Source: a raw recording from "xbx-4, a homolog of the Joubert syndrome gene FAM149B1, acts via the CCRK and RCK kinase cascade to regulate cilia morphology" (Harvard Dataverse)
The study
The authors study XBX-4, the worm homolog of the Joubert syndrome protein FAM149B1, in sensory cilia. The deposit holds time-lapses of GFP-tagged XBX-4 in amphid, phasmid and AWA cilia of wild-type and dyf-18 mutant worms (DYF-18 is the CCRK kinase), with kymographs and particle velocities.

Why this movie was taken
It is one of many recordings made to look for and measure XBX-4 movement in cilia. All deposited recordings are included, also those filed as not moving or discarded, so movement should not be assumed. It shows the tail of a live dyf-18 mutant, at the phasmid cilia. Grey is XBX-4::GFP, from the xbx-4 promoter (promoter and tag order inferred from the file name); dendrites and autofluorescence may also appear. Single panel, one focal plane, 512 x 512 px, 0.133 µm per pixel; 314 frames, 0.301 s apart, 0 to 94.1 s. No stimulus is recorded; age, immobilisation and body orientation are unknown. Smoothed, gamma 0.5, fixed contrast (brightest spots may clip), no bleach correction. The stack was probably motion-aligned: shifting black edges and whole-image jumps or rotations can be artefacts.

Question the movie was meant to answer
Does XBX-4::GFP move along phasmid cilia in a dyf-18 mutant, and if so, in which direction and how fast?

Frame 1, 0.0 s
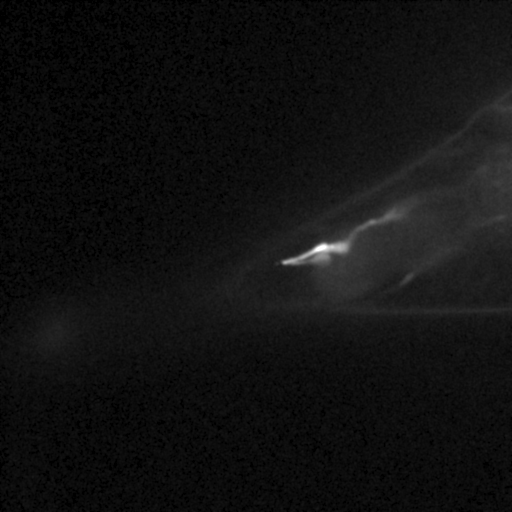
The system is a phasmid, a chemosensory organ in the worm's tail. On each side, two neurons, PHA and PHB, send dendrites rearward, each ending in a cilium that runs through a glial channel toward a pore in the cuticle. In such cilia, intraflagellar transport normally carries cargo along microtubule doublets: kinesin-II and OSM-3 drive trains to the tip, and dynein-2 returns them, at roughly 1 µm/s. DYF-18 is known to act upstream of the kinase DYF-5 to restrain cilium length, partly through this transport (PMC9391949). The experiment asks whether XBX-4 still travels along cilia without DYF-18.

At the start, XBX-4::GFP is concentrated in the ciliary region, far above its level in the dendrite. Two processes, probably the PHA and PHB cilia of one side, extend about 6 µm from paired swellings toward the tail tip and converge distally. The strongest signal sits at the upper of these swellings, which may be ciliary bases. The upper process has a second swelling 2.5–3 µm farther forward, where the dendrite joins. Wild-type phasmid cilia are about 8 µm long behind a 1 µm periciliary compartment (PMC11043347), so that forward swelling could instead be the dendritic ending, with the brightest pool already inside the cilium. A thinner, crooked dendrite leads forward and fades, probably leaving focus. Loss of DYF-18 therefore does not exclude XBX-4 from the cilia, if these assignments hold. One frame cannot tell moving trains from a static or diffusing pool.

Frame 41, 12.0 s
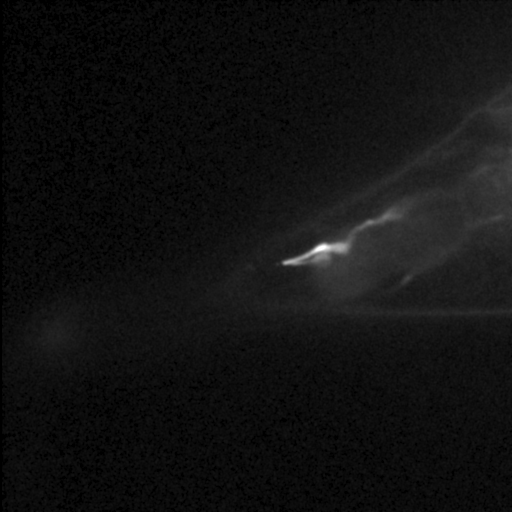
XBX-4::GFP moves along the upper dyf-18 cilium toward its tip. A faint local brightening emerges from the bright swelling near 9 s and runs down the shaft at about 0.6–0.7 µm/s, reaching roughly mid-shaft, about 3.3 µm beyond the swelling, by 12.0 s. It adds only about a tenth to the static signal, so it is easily missed at a glance. Its steady one-way travel fits an anterograde intraflagellar transport train carrying XBX-4, although no motor is labelled here. A weaker and slower tipward streak in the first 7 s is less certain.

Between the upper process's two swellings, a small XBX-4 spot also shifts about half a micrometre tipward, mostly between 8 and 10 s, and merges with the distal swelling. That could be material approaching or entering the cilium, but it is one slow event and its compartment is unknown.

Most XBX-4 stays put: the swellings remain richest, the two processes keep their length, and the dendrite stays weaker. A large, slowly changing pool therefore coexists with a small moving fraction. No train can be followed in the lower cilium or back toward the base. Slight shifts of the tail outline and forward tissue are probably body movement or focus drift.

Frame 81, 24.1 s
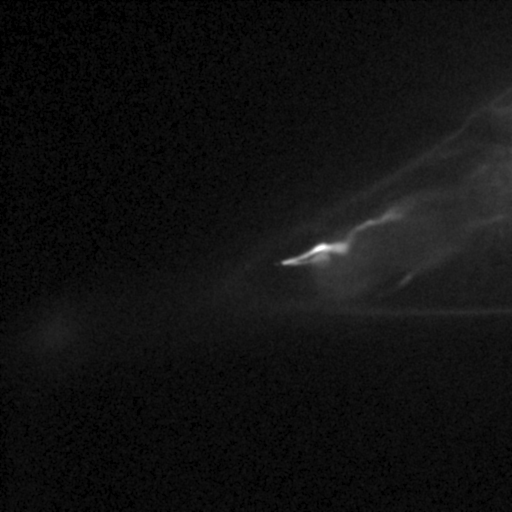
XBX-4 transport continues in the upper dyf-18 cilium. The tipward train that was halfway down the shaft at 12 s nears the converged tips by about 14.4 s, having covered some 3.5 µm in 5.4 s at about 0.7 µm/s. Another sets out from the bright swelling near 23 s and has begun its run by 24.1 s. Between them, a fainter tipward streak from about 18 to 24 s is too weak to be sure of. In each clear case a local brightening passes successive points of the shaft in order, whereas a focus change would brighten them together.

The overall distribution changes little despite this traffic: the swellings stay richest, both processes keep their length, and the dendrite remains weaker. XBX-4 has not obviously piled up at the tips or drained from the shafts, so deliveries this small must be roughly balanced by return, diffusion or loss. No returning train is visible, and none can be followed in the lower cilium, so how XBX-4 gets back is unknown.

The tissue farther forward changes slightly in sharpness, probably from slight body movement or focus drift.

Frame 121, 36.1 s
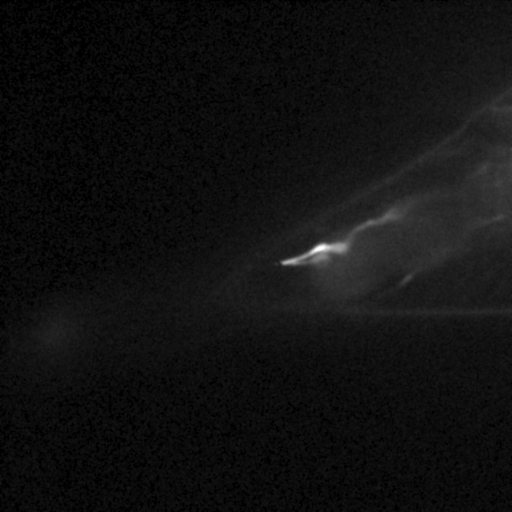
Two more XBX-4 trains travel toward the tip of the upper dyf-18 cilium. The one that left near 23 s crosses the shaft by about 28 s at about 0.6 µm/s. The next leaves near 32.4 s at about the same speed and is well past mid-shaft at 36.1 s. Their similar speed and common direction strengthen the reading of motor-driven anterograde transport, because diffusion would spread the protein both ways. Whether kinesin-II, OSM-3 or both pull them cannot be told from XBX-4 alone.

The large pool keeps its pattern, richest at the swellings, present to the distal ends and weaker in the dendrite. It dims modestly: the forward swelling loses roughly a seventh of its signal between 12 and 36 s and the lower swelling less. Bleaching or slow focus drift is the likelier cause, since nearby tip signal does not fall, but gradual loss of XBX-4 is not excluded. The base-rich distribution could reflect retention there or simply the volume of the swollen regions. No train can be followed in the lower cilium or back toward the base.

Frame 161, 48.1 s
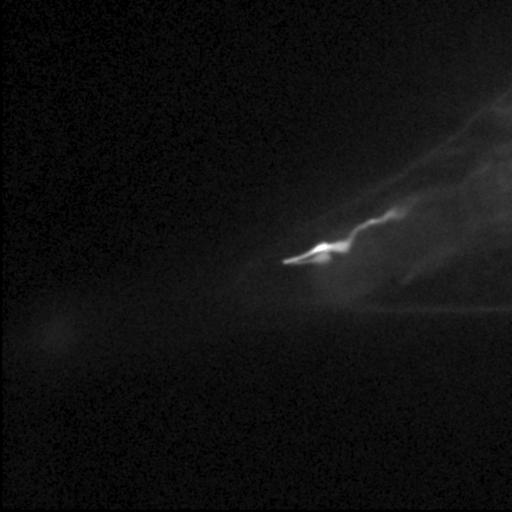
The XBX-4 train that left near 32 s reaches the converging tips of the dyf-18 cilia at about 38 s, still moving tipward at about 0.6 µm/s. The worm's tail then shifts slightly through the focal plane, starting abruptly near 41 s and settling by about 45 s. The lower cilium's swelling, the upper process's forward swelling and the dendrite become brighter together, while the tip, a faint dot beyond it and a short streak deeper in the tail dim together. Such simultaneous, opposite changes in separate structures fit a small tilt or depth change better than delivery of protein, which passes along the shaft over several seconds.

The sharper view strengthens the two-cilium reading: each process has its own XBX-4-rich swelling, set slightly apart before the two converge. Basal enrichment is therefore unlikely to come only from overlap of the two cells. The distal end draws in by only 0.1–0.2 µm, too little amid this shift to call shortening. From about 41 s the focus change hides weak movement, so the lack of a clear further train does not mean that transport paused. No returning train is visible.

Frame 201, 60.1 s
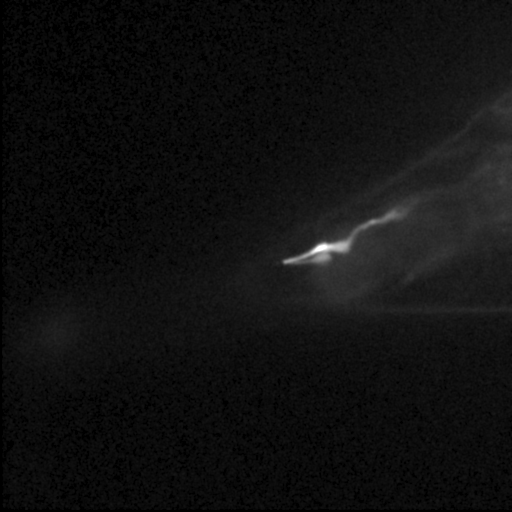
The phasmid settles after the earlier shift, and two faint XBX-4 streaks appear to run toward the tip of the upper dyf-18 cilium, one from about 49 to 55 s and one from about 55 to 60 s. Both travel at about 0.6 µm/s. They are weak enough to be less than certain, but their direction and speed match the clearer earlier trains, so transport has probably continued in this view. No movement toward the base stands out, and none can be followed in the lower cilium.

The bulk distribution is steady. The swellings remain the richest sites, the two processes still converge distally, and the dendrite keeps its crooked course. The lower swelling stays as compact and nearly as bright as it became near 44 s, and the distal end does not visibly draw in further. A lasting step followed by stability fits a small change in depth or tilt better than a passing pulse of protein or ongoing shortening, although a pool that then stayed at the base is not strictly excluded. The tissue farther forward changes slightly in form and sharpness, probably as the body moves a little around the aligned cilia.

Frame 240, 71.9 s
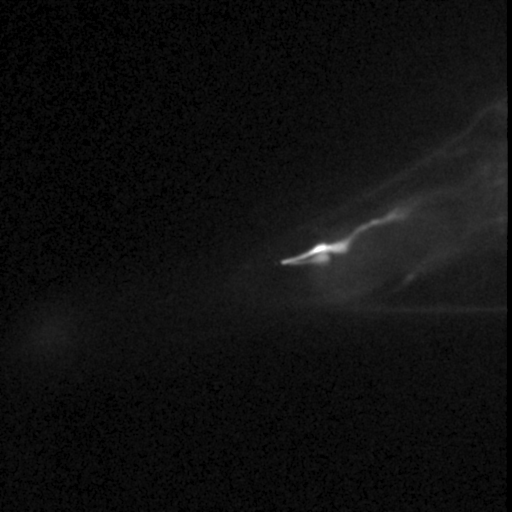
The clearest XBX-4 train yet leaves the bright swelling of the upper dyf-18 cilium near 62 s and runs down the shaft to near the tip by about 68.7 s, at about 0.5 µm/s. The shaft also brightens as a whole for a moment near 62 s, which is probably optical, but the moving part then passes successive points in order. This again fits anterograde transport. No train can be followed back toward the base or in the lower cilium.

The worm's tail moves at the same time. From about 62 s a short, thin process farther forward comes into focus. It is sharpest near 64 s as the tail outline bends, and has largely faded by 66.1 s. The streak deeper in the tail reappears over the same seconds. The dendrite's sharp bend beside the forward swelling begins to open and stays gentler through 71.9 s, so the posture or viewing angle has changed lastingly. The two forward structures could be parts of a neurite, perhaps from the other phasmid, but lie outside the cilia and are not evidence about transport.

The lower swelling does not return to its earlier, weaker form even though the streak reappears. A simple reversal of the earlier focus shift is therefore unlikely; the tail may have tilted or bent differently, or some XBX-4 may have stayed at that base.

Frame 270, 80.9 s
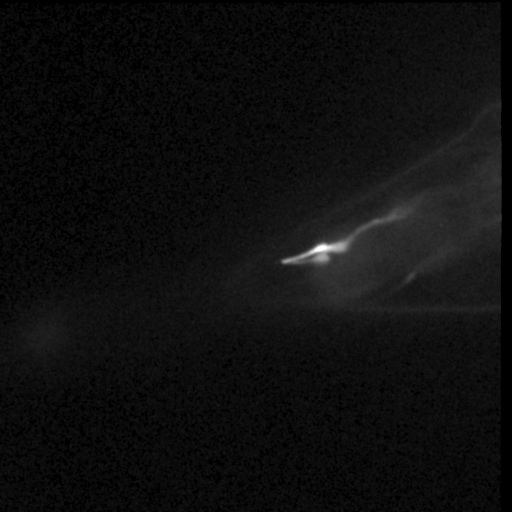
A new XBX-4 train leaves the bright swelling of the upper dyf-18 cilium near 79 s and is moving tipward at 80.9 s, more slowly than most earlier ones. A fainter tipward streak between about 72 and 78 s, near 0.6 µm/s, is too weak to be sure of. No train can be followed back toward the base or in the lower cilium. The moving fraction is small, so the base-rich distribution and the length of the processes do not visibly change.

The tail also keeps tilting or bending slowly. The lower swelling brightens a little, the upper process's forward swelling and dendrite dim, and the deeper streak sharpens. Opposite trends in neighbouring structures fit a gradual change in depth better than exchange of XBX-4 between them. The dendrite's bend remains gentler than it was at 60 s. The whole tail slides headward about 0.8 µm, judging by the growing alignment offset, and the aligned view removes this from the cilia.

Over 81 s, XBX-4 has therefore combined intermittent tipward transport with nearly constant amounts at base, shaft and tip. Return by diffusion or by trains too dim to see would both allow this.

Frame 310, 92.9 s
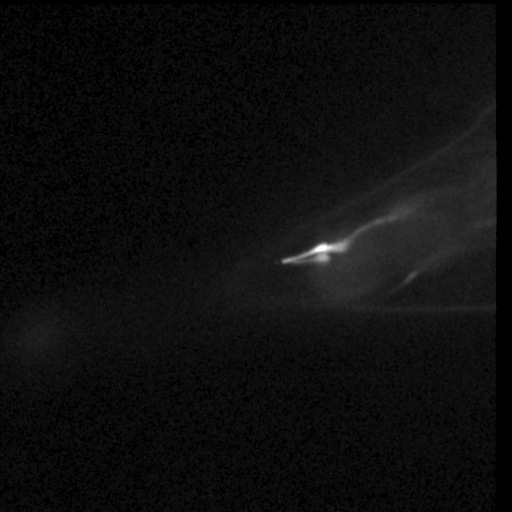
The XBX-4 train that left near 79 s continues down the upper dyf-18 cilium and nears the tip at about 88 s. Its average of about 0.4 µm/s is the slowest of the clear trains, and part of its last stretch overlaps a small image step near 87 s. A very faint streak from about 89 to 91 s may be another tipward train, but is too weak to count. No train can be followed toward the base or in the lower cilium.

XBX-4 still enters and moves within a cilium lacking DYF-18, while most of it remains in a base-rich pool without large net gain or loss. The lower swelling stays compact and the processes converge at an unchanged length. The forward swelling and dendrite keep dimming, the dendrite's bend opens a little more, and the deeper streak stays sharp, which fits continued slight tilt or focus change. The alignment offset grows by about another 0.7 µm, so the tail is probably still creeping headward.

Without a matched wild-type measurement here, neither the slow speed nor the stable pool can be attributed to loss of DYF-18.

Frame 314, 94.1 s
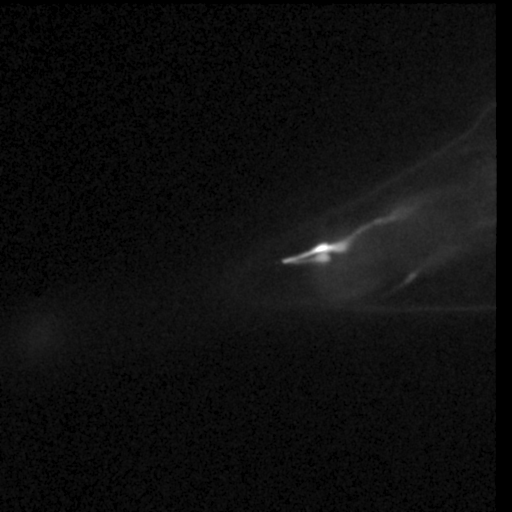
XBX-4::GFP keeps the same base-rich distribution in the dyf-18 cilia through the last 1.2 s, and no train is visible on the shaft in this short window. At the 0.4–0.7 µm/s of the clear trains seen earlier, one would cover only about 0.5–0.8 µm here, too short a run to identify confidently against the static signal. Clear trains have also been many seconds apart, so a quiet second is expected and does not show that transport has stopped.

The recording therefore ends with XBX-4 present in cilia lacking DYF-18, its bulk distribution nearly steady, and a small fraction having travelled repeatedly toward the tip of one cilium. Tipward transport is seen; how XBX-4 returns, and how much of the large pool is anchored or freely diffusing, remain unresolved.

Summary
Phasmid neurons PHA and PHB sense chemicals through cilia at their dendritic endings. Intraflagellar transport normally carries material along ciliary microtubules, and DYF-18 is known to act upstream of DYF-5 to restrain cilium length (PMC9391949). In this dyf-18 mutant, XBX-4::GFP is concentrated in swellings near the probable ciliary bases, extends along two converging processes and is weaker in the dendrite. That bulk pattern persists from 0 to 94.1 s. On top of it, faint trains of XBX-4 repeatedly run along the upper cilium toward its tip. A mostly retained or slowly exchanging pool therefore coexists with a small transported fraction.

The larger changes are probably mechanical. Near 41–45 s the lower and forward swellings and the dendrite brighten while the tip and a deeper streak dim together. From about 62 s the streak returns and the dendrite's sharp bend begins to open, continuing gradually to the end. The lower swelling later brightens a little as the forward swelling dims, which fits slow tilt. After about 68 s the tail also creeps headward.

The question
Yes: XBX-4::GFP moves in this dyf-18 mutant, in the upper of the two cilia. Five clear trains go from base to tip, starting near 9, 23, 32, 62 and 79 s, at about 0.7, 0.6, 0.6, 0.5 and 0.4 µm/s (mean about 0.55 µm/s). Several fainter tipward streaks, including two between 49 and 60 s, have similar speeds but are less certain. Each clear train adds only about 10–15% to the local signal. No train toward the base was found; a returning one as bright as these would probably have stood out, but a dimmer one would not. None could be followed separately in the dimmer lower cilium, and near the converged tips the two cannot be separated. The brightest swelling could also hide movement.

Transport by anterograde intraflagellar trains is the best explanation, but no motor or train marker is imaged. Another dyf-18 recording also shows tipward streaks. Two wild-type recordings showed no clear trains, but overlap, bright static signal and residual jitter made that comparison too insensitive to judge DYF-18's effect.

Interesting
1. XBX-4 trains go out, but none is seen coming back, while the tips do not steadily fill. XBX-4 may detach and diffuse back, or return in dimmer trains. Confidence in the one-way appearance is good, in the mechanism low. Photobleaching the tip, with a second-colour train marker, would test this.

2. The upper process has two XBX-4-rich swellings, roughly 2.5–3 µm apart. Wild-type phasmid cilia are about 8 µm long with a 1 µm periciliary compartment (PMC11043347), so the forward one could be the dendritic ending and the brightest one a region within the cilium; or they could belong to different cells. A small spot moves slowly between them and merges with the distal one by about 10 s. Confidence is moderate for the swellings and low for their identity. Transition-zone and basal-body markers would settle it.

3. The dendrite's bend opens from about 62 s while the ciliary shape is kept. The body may be pulling the dendrite against cilia anchored near the cuticle, but the deeper streak's small headward offset, about 0.3 µm, does not grow with the bend, and tilt could mimic it. Volume imaging with membrane and glial markers would test this.

4. The lower swelling stays brighter after 44 s. A lasting tilt is likelier than XBX-4 recruitment, with moderate confidence. A second, uniform ciliary label imaged in volumes would separate them.

